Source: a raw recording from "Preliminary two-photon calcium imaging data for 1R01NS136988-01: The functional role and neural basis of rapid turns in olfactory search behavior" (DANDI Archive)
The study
In the fruit fly central complex, GLNO neurons relay self-motion information through the paired noduli to the EPG compass neurons, which track heading. The authors image left and right GLNO neurons in tethered flying flies during mechanical or visual stimulation simulating rotation at different speeds, to ask how mechanosensation helps estimate self-rotation during rapid flight turns (saccades).

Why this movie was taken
It is one of many recordings, from a mechanosensory session of a 3-day-old female (sub-04; UAS-GCaMP7f; UAS-tdTomato x R76E11-Gal4), not chosen for its content. Left panel: GCaMP7f, brighter when calcium rises. Right panel: tdTomato, an activity-independent reference of the same field; channels were assigned from their dynamics because the file's labels appear swapped. The two noduli lie one above the other; which is the fly's left is not stated, and the picture may be rotated or mirrored. The clip is a mid-recording excerpt of 59.67 s (157 frames, about 0.38 s apart, each averaging 6 raw frames), so faster changes are blurred. Contrast is fixed within each panel; motion and bleaching were not corrected. Stimulus times, wing movements and scale are not given.

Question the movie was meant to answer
Does GLNO calcium in each nodulus change during a flight session with mechanosensory stimulation, and how do the two noduli compare over time?

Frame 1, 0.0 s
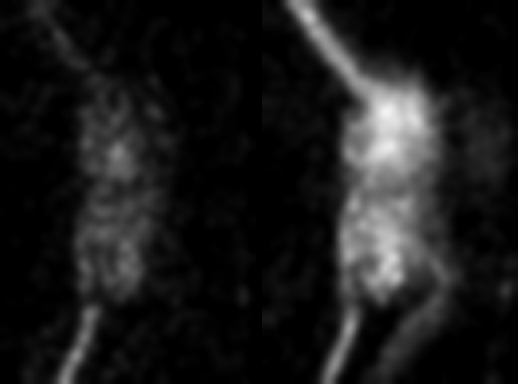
The GLNO neurons are carrying rotation signals, if any, at a low level. Their terminals occupy the paired noduli, two small midline neuropils of the central complex, here lying one above the other, each joined by a neurite that brings in signals from outside. In other work, R76E11 labels ipsilateral cells with input in the lateral accessory lobe and gall and boutons almost only in the dorsal nodulus compartment (PMC6283239), and GLNO cells provide input to PEN neurons there (PMC9477501). PEN cells push the EPG heading bump around its ring, so a left-right difference in GLNO activity could tell the compass which way, and how fast, the fly turns. The experiment asks whether mechanical cues simulating rotation drive this pathway.

At present GCaMP7f is faint in both noduli, slightly stronger overall in the lower, with one small brighter patch in the upper, so calcium is probably low on both sides. The tdTomato reference shows the arbors are well labelled and in focus, and is stronger in the upper nodulus. The neurite entering the lower nodulus nevertheless has the stronger GCaMP7f signal. That may mean more calcium in that axon, but unequal expression of the two reporters could also explain it; only change over time can separate these. Whether a stimulus is on now is unknown.

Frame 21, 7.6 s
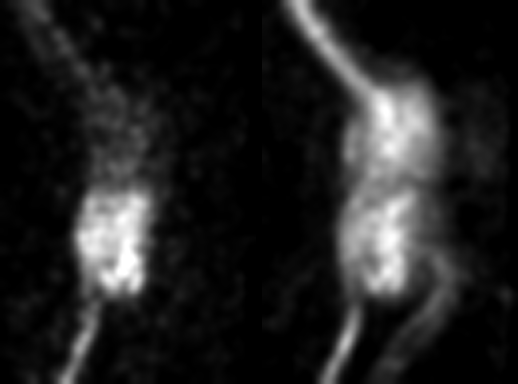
The two GLNO populations are active in turn, as expected if each side signals rotation in one direction. The upper arbor brightens briefly at 0.8 s, then the lower becomes strongly active by 1.5 s and fades until about 3 s. The upper takes over again from 3.4 to 5.7 s, strongest in its part nearest the other nodulus, while the lower sinks to its faintest level yet. The two are nearly equal at 6.5-6.9 s, and by 7.3 s the lower arbor is strongly active while the upper stays low. The tdTomato reference changes far less, so movement or focus cannot explain these switches; its slight gain in whichever arbor is active is probably GCaMP bleed-through.

The neurites follow their own arbors about one frame later: the lower one peaks at 1.9 s and dims through the upper event, as the upper one gains. The lower neurite's early brightness was therefore not purely unequal expression.

In walking flies, PEN activity also flips between the noduli as the fly turns one way and the other (PMC5440168). Probably opposite rotations, imposed or attempted by the fly, drove these events, but without stimulus or wing records the cause stays open.

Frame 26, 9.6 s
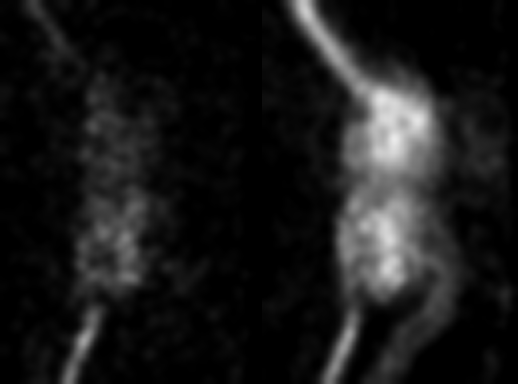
The lower GLNO arbor is shutting down, and the upper one does not take over, so the left-right difference sent toward the compass shrinks to a small remainder. GCaMP7f in the lower nodulus eases only slightly until about 8.4 s, then falls faster, leaving a faint excess over the upper nodulus by 9.6 s. The fall spans the whole arbor, while the upper nodulus stays low without a rebound, so activity on one side need not be followed by activity on the other.

GCaMP7f signals in fly neurons can halve in about 0.3 s (PMC10060165), so a fall lasting well over a second probably reflects drive that tapers off, though slow calcium clearance could add to it. A turn, or a stimulus, that slows or ends would fit.

The lower neurite stays bright through 9.2 s as its terminals dim, and only then begins to fall, so its calcium probably lags that of the terminals. The tdTomato outline holds, with a slight dimming in the lower nodulus that supports bleed-through.

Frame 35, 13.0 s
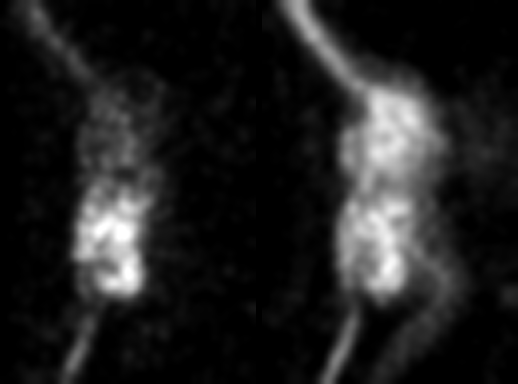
The GLNO pair runs through the same alternation again, upper side first and then lower, so the imbalance sent toward the compass reverses twice. The noduli are matched at 9.9 s. GCaMP7f doubles in the upper arbor by 10.3 s, again mostly in the part nearest the other nodulus, and stays near that level until 12.2 s, while the lower arbor sinks below its 9.6 s level. The upper has partly faded and the lower begun to rise at 12.6 s, and by 13.0 s the lower arbor is very active and the upper nearly quiet.

This joint rise and fall suggests push-pull drive: opposite rotations exciting one side while withdrawing excitation from, or inhibiting, the other. Both onsets take about 0.4 s, the limit of the frame rate, so each turn or stimulus change was probably abrupt. The tdTomato reference mainly brightens in the active arbor, consistent with bleed-through.

The lower neurite loses most of its GCaMP7f signal during the upper event and partly recovers at 13.0 s, behind its terminals. That fits slowly changing axonal calcium better than a fixed resting component.

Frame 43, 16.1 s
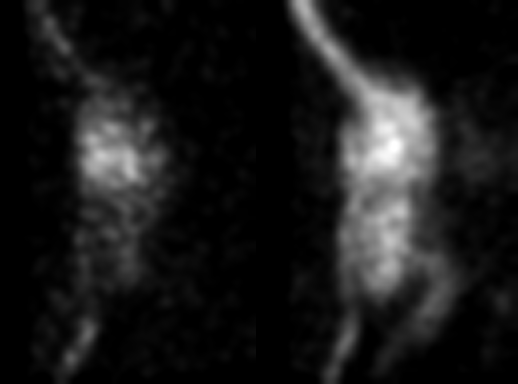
The GLNO pair switches sides a third time, but only after the lower side has run down. The lower arbor holds strong calcium until about 14.5 s, starts to fall by 14.9 s and keeps only a small excess over the quiet upper arbor at 15.7 s. The upper arbor stays low throughout this decline. Its GCaMP7f then triples by 16.1 s, again mainly beside the other nodulus, while the lower sinks further. Drive therefore probably slowed before reversing, as a turn or stimulus changing direction would, although calcium clearance smooths the decline and no fully balanced frame is seen. The final opposite changes still fit push-pull drive.

The lower neurite gains GCaMP7f during the plateau, is brightest at 14.9 s as its terminals fade, then dims, supporting lagging axonal calcium. A slight tissue shift at 16.1 s makes its last dimming less certain, but cannot explain the opposite changes in the noduli.

Lower-side events remain brighter despite weaker tdTomato there, suggesting stronger responses, unless the reporters are unequally expressed.

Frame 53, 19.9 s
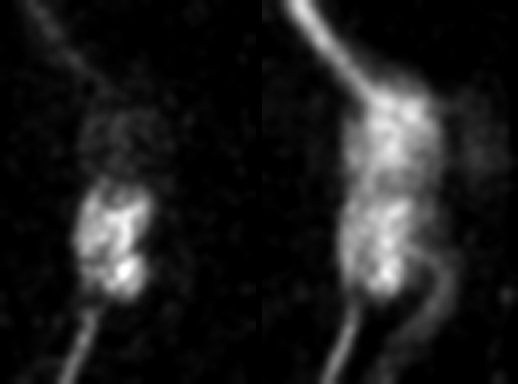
The GLNO pair drops from a strong upper-side event into weak, changing imbalances for about two seconds, then swings strongly to the lower side. The upper arbor peaks at 16.4 s and has lost most of its excess GCaMP7f by 17.2 s, while the lower rises from its suppressed level. Between 17.2 and 18.0 s the lead then changes with each frame, lower, upper, lower, always by a small margin. These brief changes are mostly opposed, so they look like weak left-right drive more than a shared input.

Both sides are dim by 18.7 s, as calcium from these small events clears, with a modest lower excess that lasts to 19.5 s. By 19.9 s the lower arbor is very active, doubling within about 0.4 s as the upper falls to near silence, so a new turn or stimulus probably began.

The upper arbor's largest drop takes about 0.4 s, so calcium can clear quickly and the slower lower-side declines more likely reflect tapering drive. The upper neurite is still bright at 17.2 s after its terminals fade, so axonal lag occurs on this side too.

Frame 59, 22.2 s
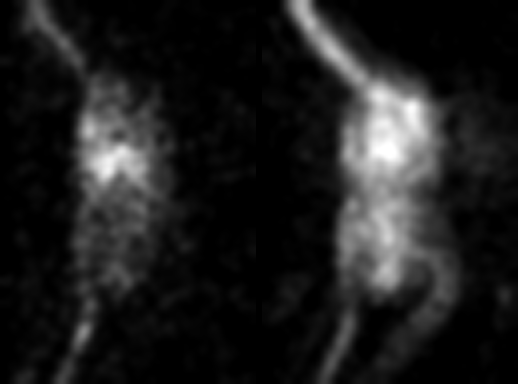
The lower GLNO arbor fires in two bouts before activity reverses to the upper side. Its excess GCaMP7f falls to about half by 20.7 s, yet the upper arbor stays quiet, and by 21.0 s the lower is fully active again. A partial pause in same-direction drive, such as two successive turns or stimulus steps, fits better than a reversal. The true reversal comes between 21.4 and 21.8 s: the lower arbor loses over half of its excess signal as the upper rises, mainly beside the other nodulus, and by 22.2 s the imbalance has grown.

That drop shows that lower-side calcium can also clear within about 0.4 s, strengthening the case that its slower declines reflect tapering drive. The upper arbor is slightly above its 19.9 s level at 21.4 s despite strong lower activity, so push-pull is not strict, or the reversal has begun within that averaged frame.

The upper neurite brightens after its terminals. The second lower bout starts as the tissue briefly moves: both neurites dim at 21.0 s in tdTomato too, so focus contributes to their apparent behaviour there, but the arbor's reference holds and its rise is real.

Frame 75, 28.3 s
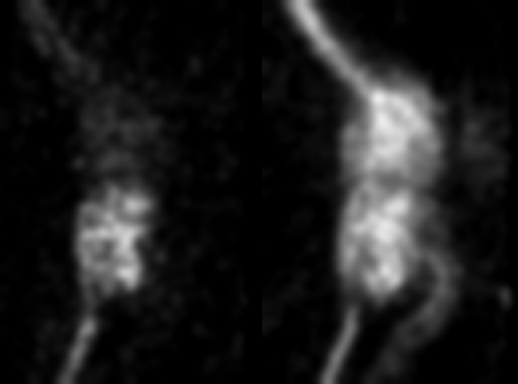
The GLNO pair finishes the upper-side event, rests in near balance, then reverses strongly to the lower side after a weaker upper bout. The upper arbor's GCaMP7f is strong until 23.7 s, most of it still beside the other nodulus, while the lower arbor sinks. The upper has partly faded by 24.1 s, and from 24.5 to 26.8 s both sides stay dim. Within that rest the lower brightens slightly at 25.6 s and the upper at 26.0 s, so left-right drive was probably weak and not simply absent.

The modest upper return at 27.2 s, with the lower unchanged, suggests weak same-direction drive. This side too can therefore fade and resume without a strong reversal between. By 27.5 s the lower arbor is very active, and by 28.3 s the upper lies below its balanced level. That fits active inhibition or withdrawal of resting excitation, although the difference is small.

The lower neurite brightens mainly at 27.9 s, about one frame after its terminals, with little change in its tdTomato, supporting a real axonal calcium rise that lags by roughly 0.4 s.

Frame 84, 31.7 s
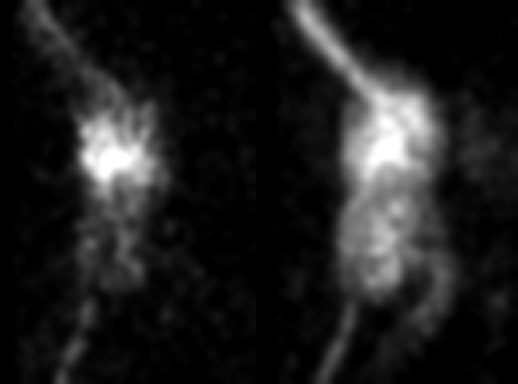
The GLNO pair swings from a second lower bout to a very strong upper-side event. The lower arbor's GCaMP7f fades over about a second, while the upper recovers from its suppressed level, so by 29.8 s the two are dim and matched. By 30.2 s the lower has tripled, within about 0.4 s, and the upper then sinks, suggesting that same-direction drive paused and resumed. At 31.4 s the two cross at a moderate level, and within the next 0.4 s the upper becomes intensely active, mostly beside the other nodulus, as the lower falls further. This rapid, opposed change fits push-pull drive during an abrupt turn or stimulus reversal.

The upper peak is about as strong as that side's event at 16.4 s. Averaged over the whole arbor, it is still below the lower arbor's peak at 30.2 s, so the lower side continues to give the brighter signal.

The upper neurite brightens after its terminals. The lower neurite outlasts its terminals at 31.4 s, supporting axonal lag, but its later dimming also appears in tdTomato, so focus may contribute.

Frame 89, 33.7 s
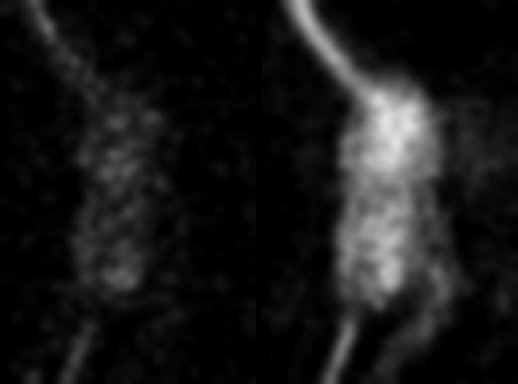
The GLNO pair winds down its strong upper-side event and settles into quiet balance, without reversing to the lower side. The upper arbor stays intensely active until about 32.1 s, then loses about a third of its excess GCaMP7f by 32.5 s and the rest over the next second. By 33.3 s the two noduli nearly match, and by 33.7 s both are dim with no clear difference. The lower arbor shows no rebound, so the imbalance available to the compass vanishes because upper-side drive ends, as when a turn or stimulus slows to a stop.

This fall takes over a second, slower than the upper arbor's drop near 17 s and slower than GCaMP7f itself usually decays, so drive probably tapered, although a larger calcium load would also take longer to clear. The tdTomato hot spot in the upper nodulus fades in parallel, as bleed-through would on this side too.

The upper neurite remains visible after its terminals fade, consistent with axonal lag. The lower neurite stays dim and changes little, as expected while its own arbor is quiet.

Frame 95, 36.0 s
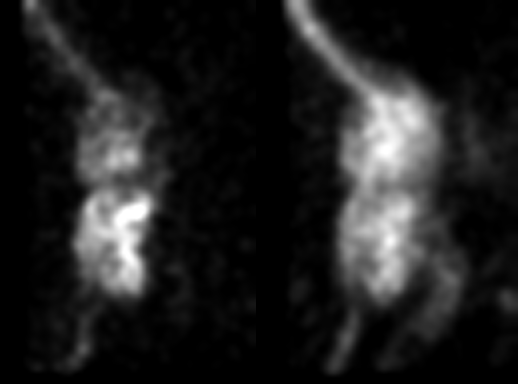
The upper GLNO arbor resumes activity after its rest, strengthens in steps, then gives way abruptly to the lower side. By 34.0 s its GCaMP7f has risen modestly as the lower arbor dims. It weakens by 34.8 s and then climbs to a strong peak at 35.6 s, mostly beside the other nodulus, while the lower stays suppressed. These intermediate levels suggest that the imbalance is graded, as a signal scaling with rotation speed would be, though stimulus speed is unknown.

By 36.0 s the lower arbor is intensely active across its whole extent, with the upper reduced but still above rest. No balanced pause is resolved, so drive probably reversed abruptly. The overlap need not mean that both sides fire together, because calcium lingers and each frame averages about 0.4 s.

The lower neurite's GCaMP7f nearly disappears during the upper event and returns with its terminals. Its tdTomato also dims at 35.6 s, with some tissue movement, so part of this may be focus.

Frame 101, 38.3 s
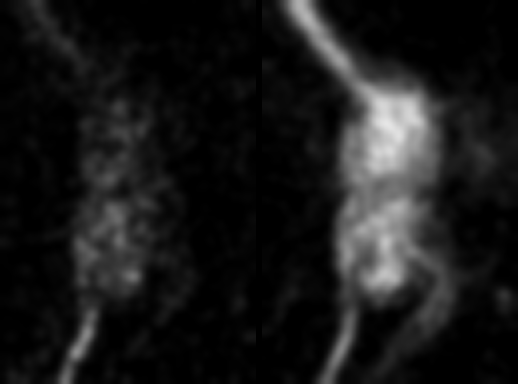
The lower GLNO arbor sustains its response for over a second, then winds down toward balance without handing over to the upper side. The upper arbor loses its leftover GCaMP7f by 36.3-36.7 s while the lower stays strong, so their overlap at 36.0 s was probably lingering calcium or frame averaging, not joint firing. The lower arbor peaks around 36.0-36.3 s, remains strong through 37.1 s, then fades over its whole extent to only a slight excess by 38.3 s. This gradual end fits a turn or stimulus that slows, and the upper arbor shows no clear rebound.

The neurites outlast their terminals on both sides. The upper one fades slowly after its arbor is quiet, with steady tdTomato, and the lower one is bright at 38.3 s, when its arbor is dim. Probably the axons clear calcium more slowly than the fine terminals, although a small focus gain may sharpen the lower neurite. The lower arbor's modest tdTomato dimming again fits bleed-through.

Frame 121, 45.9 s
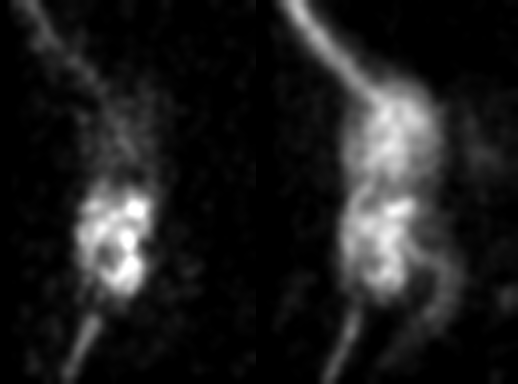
The GLNO pair completes two reversals, lower to upper and back, with repeated bouts on both sides. The lower arbor fires at 38.6-39.4 s, eases at 39.8 s and returns to full strength at 40.2 s while the upper stays low. By 40.9 s the upper leads, mostly beside the other nodulus. It fades by 42.8 s, when the two are dim and nearly matched, then is strong again at 43.2 s as the lower sinks near silence, so same-direction drive probably eased and resumed. By 44.8 s the lower dominates, but at 45.1 s it drops back while the upper brightens, leaving the two equal for one frame. The lower then recovers, and by 45.9 s it is intense and the upper faint. That brief opposed return suggests a short hesitation or counter-turn; other overlaps probably reflect lingering calcium and frame averaging.

The lower neurite is still faint at 44.8 s, when its terminals are strong, and recovers by 45.9 s. That fits a lag on the rise as well as the fall, but its tdTomato also dims from 44.8 to 45.5 s as the tissue shifts, so focus may contribute. The upper neurite again outlasts its terminals.

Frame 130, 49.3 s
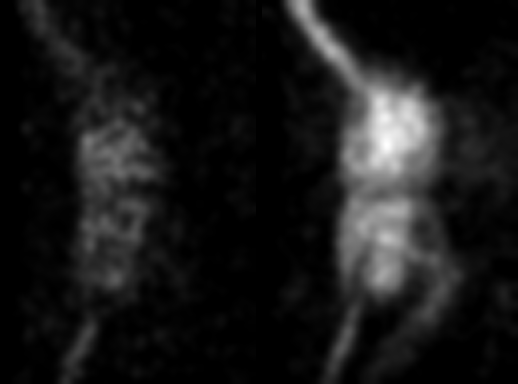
The lower GLNO arbor dips briefly, holds a strong response for about a second and then winds down. Its GCaMP7f falls by about half at 46.3 s with only a slight gain in the upper arbor, and is fully back at 46.7 s, so same-direction drive probably paused. It then eases until 47.4 s, loses most of its excess by 48.2 s, and is close to the upper by 48.6-49.0 s. The upper arbor stays low throughout this fall, so the lower side's drive probably tapered off, as in a slowing turn or stimulus, with no immediate reversal.

By 49.3 s the upper arbor has risen modestly beside the other nodulus, and the lower arbor is also slightly brighter. One frame cannot show a shared input, because averaging over about 0.4 s could merge two brief events that were really opposed. The small tdTomato gain in the upper nodulus is about what bleed-through from this rise would give.

The lower neurite brightens during the plateau, remains bright at 48.2 s as its terminals fade, and then dims with fairly steady tdTomato, again supporting axonal lag.

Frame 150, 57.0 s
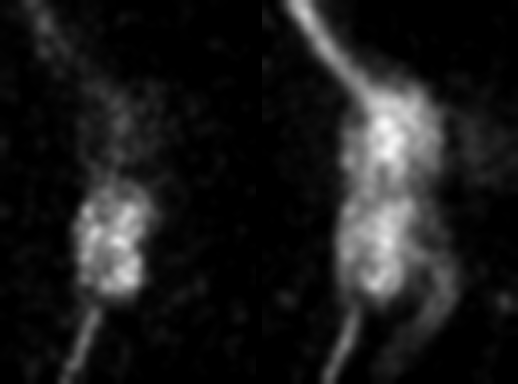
The GLNO pair alternates strongly and repeatedly: lower, upper, lower, upper, then lower again. At 49.7-50.1 s the lower arbor is very active while the upper stays low. Both are moderate at 50.5 s, and by 50.9 s the upper is intense and the lower nearly quiet. The 50.5 s overlap is therefore a handover, with lingering lower calcium meeting rising upper calcium inside one averaged frame, and gives no support for shared input.

The upper fades over about a second and the lower is active again at 52.8 s. By 53.9 s the lead has returned to the upper, which reaches its brightest level at 54.3-54.7 s beside a nearly silent lower arbor. The lower dominates from 55.5 s, eases at 56.2 s without a clear upper response, and is strong again at 56.6-57.0 s. The unequal peaks again suggest graded push-pull drive, perhaps from rotations of different speed.

The lower neurite's GCaMP7f largely follows its terminals, but its tdTomato dims as the tissue shifts at 49.7 and 54.3 s, so focus exaggerates some of its changes. The arbors' reference changes too little to explain theirs.

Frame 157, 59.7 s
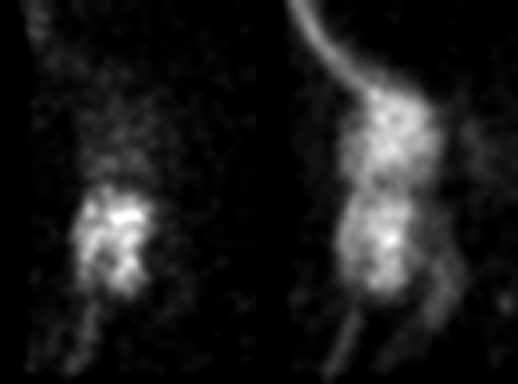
The lower GLNO arbor winds down, pauses and then fires strongly again, with no upper-side turn between. Its GCaMP7f drops sharply by 57.4 s, then declines more slowly to a slight excess at 58.9 s, so drive probably fell and then tapered. The upper arbor stays low throughout. By 59.3 s the lower arbor is intensely active, especially beside the upper nodulus, and at 59.7 s it is still strong and a little more even. Most of this unevenness probably comes from focus, because the reference in the arbor's far part also dims relative to the near part; only a small near-side excess remains after allowing for it.

Tissue movement accompanies the new response and dims both neurites, but the arbor's tdTomato changes too little to explain a nearly threefold rise. The lower neurite outlasts its fading terminals before the movement, but its later dimming also appears in tdTomato, so focus contributes.

Across the movie, GLNO calcium mostly alternates between noduli, with pauses and repeats on one side. That fits graded, direction-selective rotation drive; whether mechanosensation supplies it remains untested without stimulus times.

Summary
GLNO neurons bring signals from the lateral accessory lobe and gall into the paired noduli (PMC6283239). In other work, they provide input to PEN neurons (PMC9477501), which shift the EPG heading bump, so a left-right GLNO difference could report turn direction and speed. Here, GLNO calcium started low (0.0 s), then alternated between the noduli for about a minute. The upper arbor peaked near 0.8, 5.4, 11, 16.4, 23, 31.7, 35.6, 41, 43, 50.9 and 54.5 s, and the lower near 1.5, 7.6, 13.8, 21, 28.3, 30.2, 36, 40, 46, 50, 52.8, 56.6 and 59.3 s. As one side rose, the other often sank slightly below its balanced level, suggesting push-pull drive. Most onsets took about 0.4 s, one frame, while some declines took over a second and some switches passed through quiet near-balance (24.5-26.8, 33.7 s). Activity also eased and resumed on one side without a clear reversal (lower 19.9-21.0 and 39.0-40.2 s, upper 34.0-35.6 s). Peak sizes varied, so the signal is probably graded. The movie ends with strong lower-side activity. With bleed-through allowed for, the tdTomato reference in the arbors changed by only a few per cent and did not follow the GCaMP7f, so movement cannot explain the alternation.

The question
The movie answers this partly. It clearly shows that GLNO calcium changes in each nodulus and that the two mostly change in opposite directions (correlation about -0.55; of the steps in which both changed clearly, 46 were opposed and 11 joint). The upper dominates at 16.4 and 31.7 s and the lower at 59.7 s, while 9.9 and 33.7 s show low, balanced activity. The lower arbor reaches brighter peaks (about four times above its floor against 3.3 for the upper) and leads more of the time (54% of frames against 34%), though reporter expression or optical sectioning could account for the difference in size. The movie cannot show that mechanosensory stimulation causes these changes, or which direction or speed each nodulus prefers, because stimulus times, wing movements and the fly's left and right are unknown. The same opposition appears in two other flies in mechanosensory sessions and two in visual sessions, so alternation alone does not identify the sense involved. Spontaneous turning attempts, or feedback from PEN neurons, which contact GLNO cells in turn (PMC9477501), could also contribute.

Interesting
1. The part of the upper arbor nearest the other nodulus responds about twice as much as the rest in every upper event (16.4, 31.7, 54.3 s), although its tdTomato is slightly weaker. Nodulus subregions may receive different input, or out-of-focus tissue may dilute the far part. I am confident of the pattern, but not the cause. The lower arbor's similar bias late in the movie is mostly explained by focus. Single-cell labelling and volumetric imaging, with GCaMP7f normalised to tdTomato, would test this.

2. Neurites lag their terminals by about 0.3-0.4 s on both sides, on the rise as well as the fall (lower 1.9 and 27.9 s, upper 17.2 s), and the lag remains after dividing by tdTomato. Thicker axons may load and clear calcium more slowly. My confidence is moderate, since the lag is about one frame. Faster, motion-corrected imaging after brief optogenetic pulses could measure both time courses.

3. From about 16 s the tissue shifts briefly and the neurites dim in tdTomato roughly every 4.6-5.4 s, with one beat missing (16.4, 21.0, 30.2, 35.6, 40.2, 45.1, 49.7, 54.3, 59.3 s), and each shift falls within a frame of a calcium rise on one side or the other. A timed stimulus that jolts the fly, or a repeated vigorous turning attempt, could cause both. My confidence is low to moderate: the coincidence exceeds chance only modestly, and the same beat was not clear in the other four sessions examined. Aligning the shifts with stimulus and wingbeat records would settle it.

